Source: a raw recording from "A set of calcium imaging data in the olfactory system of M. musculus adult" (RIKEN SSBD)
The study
In vivo two-photon GCaMP imaging of the adult mouse olfactory system, from sensory neurons to mitral/tufted cells, comparing activity during nasal airflow and during odors at several dilutions.

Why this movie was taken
It is one of many trials, here with increased nasal airflow (rates unknown) as the stimulus; another trial in the record uses amyl acetate. The field is olfactory bulb glomeruli; that the signal comes from mitral/tufted cell dendrites is inferred, and the GCaMP variant is not recorded. Artificial sniffing is inferred at one cycle per 0.6 s, about six frames. Both panels show the same 461 x 24 µm strip, 0.66 µm per displayed pixel. Top: fluorescence in gray, fixed contrast, lightly smoothed. Bottom: dF/F against the mean of 36-41 s, 4 µm blur: black no change, red +30%, yellow +80%, white +150% or more, blue -25%, cyan -50%. Detector offset is not subtracted, so dF/F may be understated. There are 271 frames, 0.103 s apart, each the mean of 3 scans, covering 36.0-63.9 s of a 70 s recording. Stimulus times are not recorded; onset near 43 s is inferred from other trials of the series and the end is unknown. Motion and bleaching are uncorrected, so tissue movement can mimic signal changes.

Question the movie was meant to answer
Does calcium signal in the glomerular strip change when nasal airflow is increased and, if so, where, when and in which direction?

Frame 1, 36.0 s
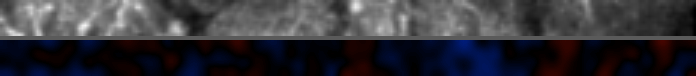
The strip crosses several glomeruli of the olfactory bulb, where axons of sensory neurons sharing one odorant receptor converge onto the apical tufts of mitral and tufted cells. GCaMP, probably in those tufts, reports calcium entering through glutamate receptors and voltage-gated channels during synaptic input and spiking. Bright branches in the glomerulus at one end look like thick dendrites, finer neuropil fills its neighbours, and the dark gaps between them are probably periglomerular cell bodies, unlabelled tissue or vessels.

From other work, olfactory sensory neurons respond to the mechanical force of airflow as well as to odorants, so each sniff can drive glomeruli rhythmically. Periglomerular and short-axon cells add inhibition, so stronger airflow could raise calcium in some mitral/tufted tufts and lower it in others. The experiment tests which happens.

For now the network is at baseline, well before the inferred onset. Most tufts sit close to their resting mean, with weak, patchy deviations in both directions. The broadest is a slight dip in a glomerulus beyond the middle of the strip, which could be a low point in its sniff-locked or spontaneous activity, but one frame cannot separate that from noise or slight tissue movement. The resting brightness reflects indicator expression as well as calcium, so brighter dendrites are not necessarily more active.

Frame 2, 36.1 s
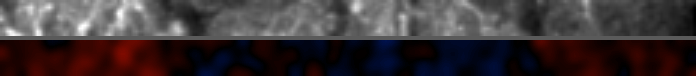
The tufts in the two end glomeruli probably took in calcium together over this tenth of a second, while the glomeruli between them did not. GCaMP signal rises weakly, well under 30%, across the glomerulus with thick dendrites and across the dimmer one at the opposite end. The middle glomeruli stay near or slightly below their mean, and the earlier dip persists in fainter form.

The rise fills whole glomeruli rather than scattered spots, as expected if tufts of many mitral/tufted cells share input from one receptor type. The dendrites keep their positions, so sideways movement is an unlikely cause, though a small focal shift remains possible.

Because the inferred stimulus onset is seconds away, this is probably baseline drive from the ongoing sniff cycle, with the middle glomeruli less airflow-sensitive, differently timed or inhibited. Spontaneous activity could look the same. Recurrence about every six frames would support sniff locking.

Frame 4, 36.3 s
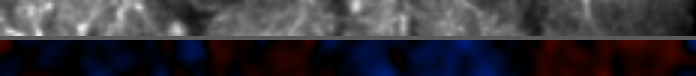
The two end glomeruli, which rose together, now part ways. Tufts in the one with thick dendrites lose their small calcium rise within about 0.2 s and end slightly below their mean, while those in the dim glomerulus at the opposite end stay raised. This weakens my suggestion of a shared drive: each may instead follow its own timing, as other work shows mitral/tufted cells peaking at different sniff phases.

The fall probably reflects calcium being pumped out and buffered after a brief input. It is quick for GCaMP, though, and most of it comes in a single frame, so a small focus shift may contribute.

Two glomeruli around and beyond the middle drift further below their mean over successive frames, consistent with calcium clearing between inputs or with inhibition from periglomerular and short-axon cells. All changes remain weak, and less than one inferred sniff cycle has passed, so this is still baseline with no rhythm established.

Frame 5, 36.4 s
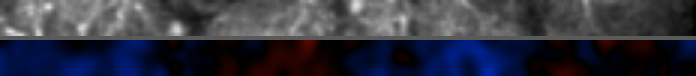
Calcium is now falling in the tufts at both ends of the strip, with the dim glomerulus lagging by about a frame. The glomerulus with thick dendrites sinks further below its mean and more uniformly, though by less than 25%. The dim glomerulus loses most of its rise and breaks into patches near baseline. The parting seen in my last note may therefore be a shared input that clears at slightly different times, rather than two independent rhythms.

The most likely process is extrusion and buffering of calcium between inputs, perhaps helped by periglomerular inhibition. The fall continues over two frames, so it is not a one-frame jolt, but a slow focus drift could do the same.

The glomerulus just before the middle stays weakly raised while the one beyond it stays low, so the whole strip is not simply dimming. These are still small baseline fluctuations, and a return of the rise over the next few frames is needed to support sniff locking.

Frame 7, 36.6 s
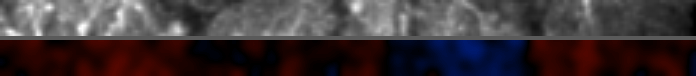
Calcium rises again in the tufts at both ends of the strip, together, about half a second after the first rise. The glomerulus with thick dendrites is still mostly below its mean but recovering at 36.5 s, then goes above it within about 0.1 s, brightest along its dendrites. The dim glomerulus rises in the same step, still well under 30%. This shared return favours a common drive over the separate timings I considered at 36.3 s.

The interval roughly fits the inferred 0.6 s sniff cycle, so each sniff probably makes sensory axons release glutamate onto these tufts, with clearance in between. One repeat is not yet a rhythm, and tissue pulsation with breathing or heartbeat could also recur.

The glomerulus beyond the middle stays below its mean, its dip only slightly shallower, so the strip is not simply brightening. Its tufts may be inhibited, weakly driven or timed differently.

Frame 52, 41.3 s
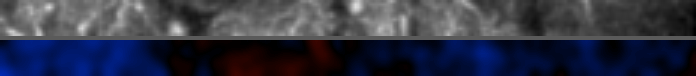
The tufts are still at baseline, and their weak cycling now repeats about every 0.6 s across the whole interval, with no step before the inferred onset. In the latest cycle the glomerulus with thick dendrites peaks at 41.0 s and falls back within about 0.3 s, a swing near 15%. This strengthens the case for sniff-locked glutamate input followed by calcium clearance.

The glomerulus beyond the middle recovers slightly above its mean about half a frame later on average, so its earlier dip was probably a timing difference rather than steady inhibition or weak drive. The dim end glomerulus also lags slightly. A narrow piece of neuropil between the middle and that former glomerulus leads the thick-dendrite glomerulus by about 0.1 s. These staggered peaks are hard to get from one focus shift of the whole field, and other work finds mitral and tufted cells locking to different sniff phases (PMC7378796).

The glomerulus before the middle shows no detectable sniff rhythm. It wanders slowly instead, rising about 7% near 38.3 s and weakly again after 40.6 s, probably through spontaneous activity or small focus changes. Both end glomeruli have meanwhile slid a few percent, as slow drift or bleaching could produce.

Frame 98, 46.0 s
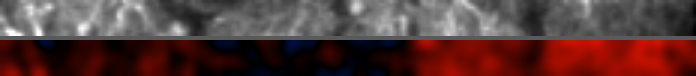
Mitral/tufted tufts in two neighbouring glomeruli, the one beyond the middle and the dim one at the end, take in calcium abruptly. From 43.1 s both climb within about 0.3 s to whole-glomerulus averages near 40% and 44%, with local patches above 55%. This fits the inferred airflow increase near 43 s: stronger flow probably makes their sensory axons release more glutamate per sniff. Their sniff-locked swings become larger than at baseline, and calcium does not clear between inputs, staying about 13% up even at the trough near 45.5-45.6 s. The response is already declining, and the following peaks reach only about 25%.

The glomerulus with thick dendrites gains less and differently. Its average climbs over about a second to some 14% near 44-45 s while its swings keep their baseline size, so its tufts gain mainly a sustained component. The glomerulus before the middle rises only 6-8% for about 0.4 s at onset, then stays within a few percent of its mean, without clear inhibition.

The rise stops sharply at a glomerular border, which suggests receptor-specific drive. The tissue shifts by less than half a micrometre, too little sideways to produce such a rise, though a change in depth may add to it.

My 36.1 s suggestion that the middle glomeruli are less airflow-sensitive fails for the one beyond the middle.

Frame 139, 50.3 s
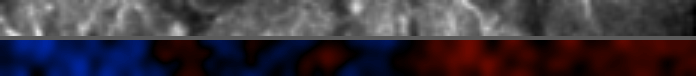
The airflow response is fading but has not ended. Tufts in the glomerulus beyond the middle and in the dim end one still hold calcium above their mean throughout the sniff cycle, even at the troughs near 49.7 and 50.3 s, but less than at 46.0 s. The decline is uneven: the former still peaks near 37% at 46.4 s, then mostly near 20%, with a stronger sniff of 28% at 49.4 s. At 50.1 s it averages about 20% and the dim glomerulus about 15%.

Sensory axons are probably releasing less glutamate per sniff, through receptor-neuron adaptation or presynaptic inhibition by periglomerular cells. With odors, prolonged stimulation weakens glomerular responses mainly by adapting the receptor neurons (PMC4585128). Airflow may also already have been reduced, since its end time is unknown. The dim glomerulus falls faster than its neighbour and the peaks rebound, which argues against uniform bleaching alone.

The glomerulus with thick dendrites loses its sustained calcium by about 48-49 s, sooner than the other two, and returns to baseline-like swings, barely above its mean at 50.0-50.1 s and clearly below it at 50.3 s. The glomerulus before the middle stays within its baseline wander, so it gives no evidence of lateral inhibition.

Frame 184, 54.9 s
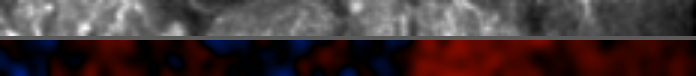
Calcium now clears almost fully between sniffs in the two glomeruli that held it throughout the cycle at 50.3 s. Near 54.5-54.6 s, tufts in the glomerulus beyond the middle and in the dim end one fall to within about 2% of their mean, then rise together to about 12% and 6% by 54.8-54.9 s. These swings are back to roughly baseline size, so both the sustained calcium and the extra calcium per sniff have largely faded. Each sniff probably again releases about as much glutamate as before the airflow increase, through adaptation, inhibition or lower airflow.

The fade is not smooth. The glomerulus beyond the middle nearly loses its response at 51.5-52.1 s, then peaks at 15-17% again at 52.4-53.0 s, so its drive varies from sniff to sniff. Such a rebound rules out bleaching as the whole explanation, though focus movement could contribute.

The glomerulus with thick dendrites keeps baseline-sized swings, from about 10% below its mean at 54.5 s to 5% above it at 54.8 s, around an average now a few percent below rest. The glomerulus before the middle wanders within about 4% of its mean without following the sniff cycle, so it gives no evidence of opposite timing or lateral inhibition.

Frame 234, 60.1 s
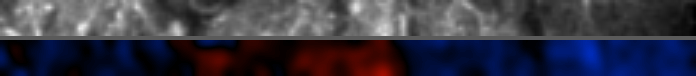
The airflow response ends and reverses. Tufts in the glomerulus beyond the middle and in the dim end one cross below their resting mean between 55.2 and 56 s and stay there throughout the sniff cycle, lowest at 57-58 s at roughly 10-15% below it. Their sniff-locked swings shrink most then, to a few percent, and recover partly by 60 s. Airflow has probably dropped, leaving adapted sensory axons to release less glutamate per sniff, perhaps with lingering presynaptic inhibition or hyperpolarised mitral/tufted cells. In an amyl acetate trial of the same field, the response collapses at about the same time and the same two glomeruli also undershoot, which favours a real after-effect.

The glomerulus with thick dendrites drops as far, to an average near 14% below its mean at 57-58 s, although it had responded less. By 59.6-59.9 s it swings between about 2% and 13% below. The narrow neuropil bordering the responders keeps cycling, with peaks at least as large as at baseline, so the sniff drive has not stopped everywhere. It dips at 59.8-59.9 s and peaks at 60.1 s, ahead of its neighbours.

The glomerulus before the middle rises about 5%, but only from 58.5 s, some three seconds after the others fell. It wandered as much at baseline, so release from lateral inhibition is possible but weakly supported.

Uniform bleaching would not spare two regions, but uneven bleaching or focus drift could contribute. The thin process in the dim glomerulus falls furthest while keeping its place.

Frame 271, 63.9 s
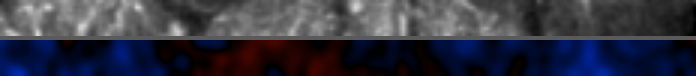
The sniff-locked rhythm is returning in the glomerulus beyond the middle, but around a lower calcium level than before the airflow increase. Its tufts sink to about 12% below their mean at 63.5 s, then climb to about 3% below it by 63.8 s. These swings are wider than at 60 s but still smaller than at baseline, so sniff-evoked glutamate release is probably recovering from adaptation or presynaptic inhibition. The dim end glomerulus cycles with it, from about 10% to 5% below its mean, without a clear gain in swing. Neither peak passes the mean, so the undershoot has not resolved.

The glomerulus with thick dendrites cycles too, about 12% below its mean at 63.5 s and 2% below at 63.8 s. The glomerulus before the middle stays raised by about 3-5% without a clear sniff rhythm. The narrow neuropil next to the responders peaks at 63.6-63.7 s, about 0.1 s before the others, and has already fallen by 63.9 s. The raised zone therefore only seems to pull back from their border, because this neuropil keeps its earlier sniff timing.

The thin process in the dim glomerulus is lower than its surroundings, but it still rises and falls in the same place, between about 6% and 16% below its mean. Deeper calcium changes in a dendrite-like branch explain this at least as well as bleaching or displacement.

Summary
Sensory axons expressing one odorant receptor converge on each glomerulus and release glamate onto what are probably mitral/tufted tufts, where GCaMP reports calcium entry. Before 43 s most tufts cycle weakly every 0.6 s, consistent with sniff-locked input and calcium clearance. The narrow neuropil just past the middle leads the others by about 0.1 s, and the glomerulus before the middle has no detectable sniff rhythm.

From 43.1 s calcium jumps within about 0.3 s in the glomerulus beyond the middle and the dim end one, to averages near 40% and 44%. It stays up between sniffs, and the swings grow. The glomerulus with thick dendrites gains about 14% on average for some five seconds without larger swings. The one before the middle rises only 6-8% for about 0.4 s. The response fades unevenly over 12 s, and by 54-55 s the swings are back to baseline size. Calcium then falls below baseline, lowest at 57-58 s, in both responders and in the thick-dendrite glomerulus. By 63.9 s the rhythm is partly back around a lowered level. Adaptation and inhibition probably shape the decline and undershoot, but neither was measured.

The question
Yes, calcium changes, but this movie answers only partly. It rises from 43.1 s in the glomerulus beyond the middle and the dim end one, less in the one with thick dendrites, and fades by about 55 s. It then falls roughly 10-15% below baseline in all three, without full recovery by 63.9 s. No glomerulus shows clear suppression during the rise. The sudden onset, sharp glomerular borders and tissue shifts too small to matter sideways favour a real calcium response.

Airflow as its cause rests on inferred timing from one trial. In a companion amyl acetate trial the same two glomeruli respond most strongly, by over 80%, so trace odorant carried by the faster stream is an alternative. Against a simple version of it, the glomerulus before the middle gains about 55% with that odor but hardly responds here. Recorded stimulus times, repeats, an odor-free control and depth correction are missing. Focus drift and bleaching could contribute, particularly to the late decrease.

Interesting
1. The undershoot lasts at least eight seconds, and the rhythm beyond the middle nearly vanishes near 57-58 s. The odor trial shows an undershoot in the same two glomeruli after its response collapses near 55 s, while the glomerulus before the middle, also strongly driven there, shows almost none. Depression may therefore depend on the glomerulus. The drop is fairly certain, its cause is not. Test: image axonal glutamate release with and without GABA-B blockade, against a calcium-insensitive reference.

2. The glomerulus with thick dendrites gains sustained calcium without larger sniff-locked swings, whereas the other two gain both. Separate mechanisms may set level and pulse size, such as slow dendritic depolarisation and phasic release. Moderate confidence. Test: vary sniff rate and flow independently while recording membrane voltage.

3. The narrow neuropil bordering the responders keeps its 0.1 s lead. Its swings are somewhat smaller while its neighbours are active and larger after they fall. Different sniff timing of mitral and tufted cells (PMC7378796) could give the lead, and changing lateral inhibition the swing size, but these are changes of a few percent. Low confidence. Test: phase-align many sniffs, image several depths and silence short-axon cells.

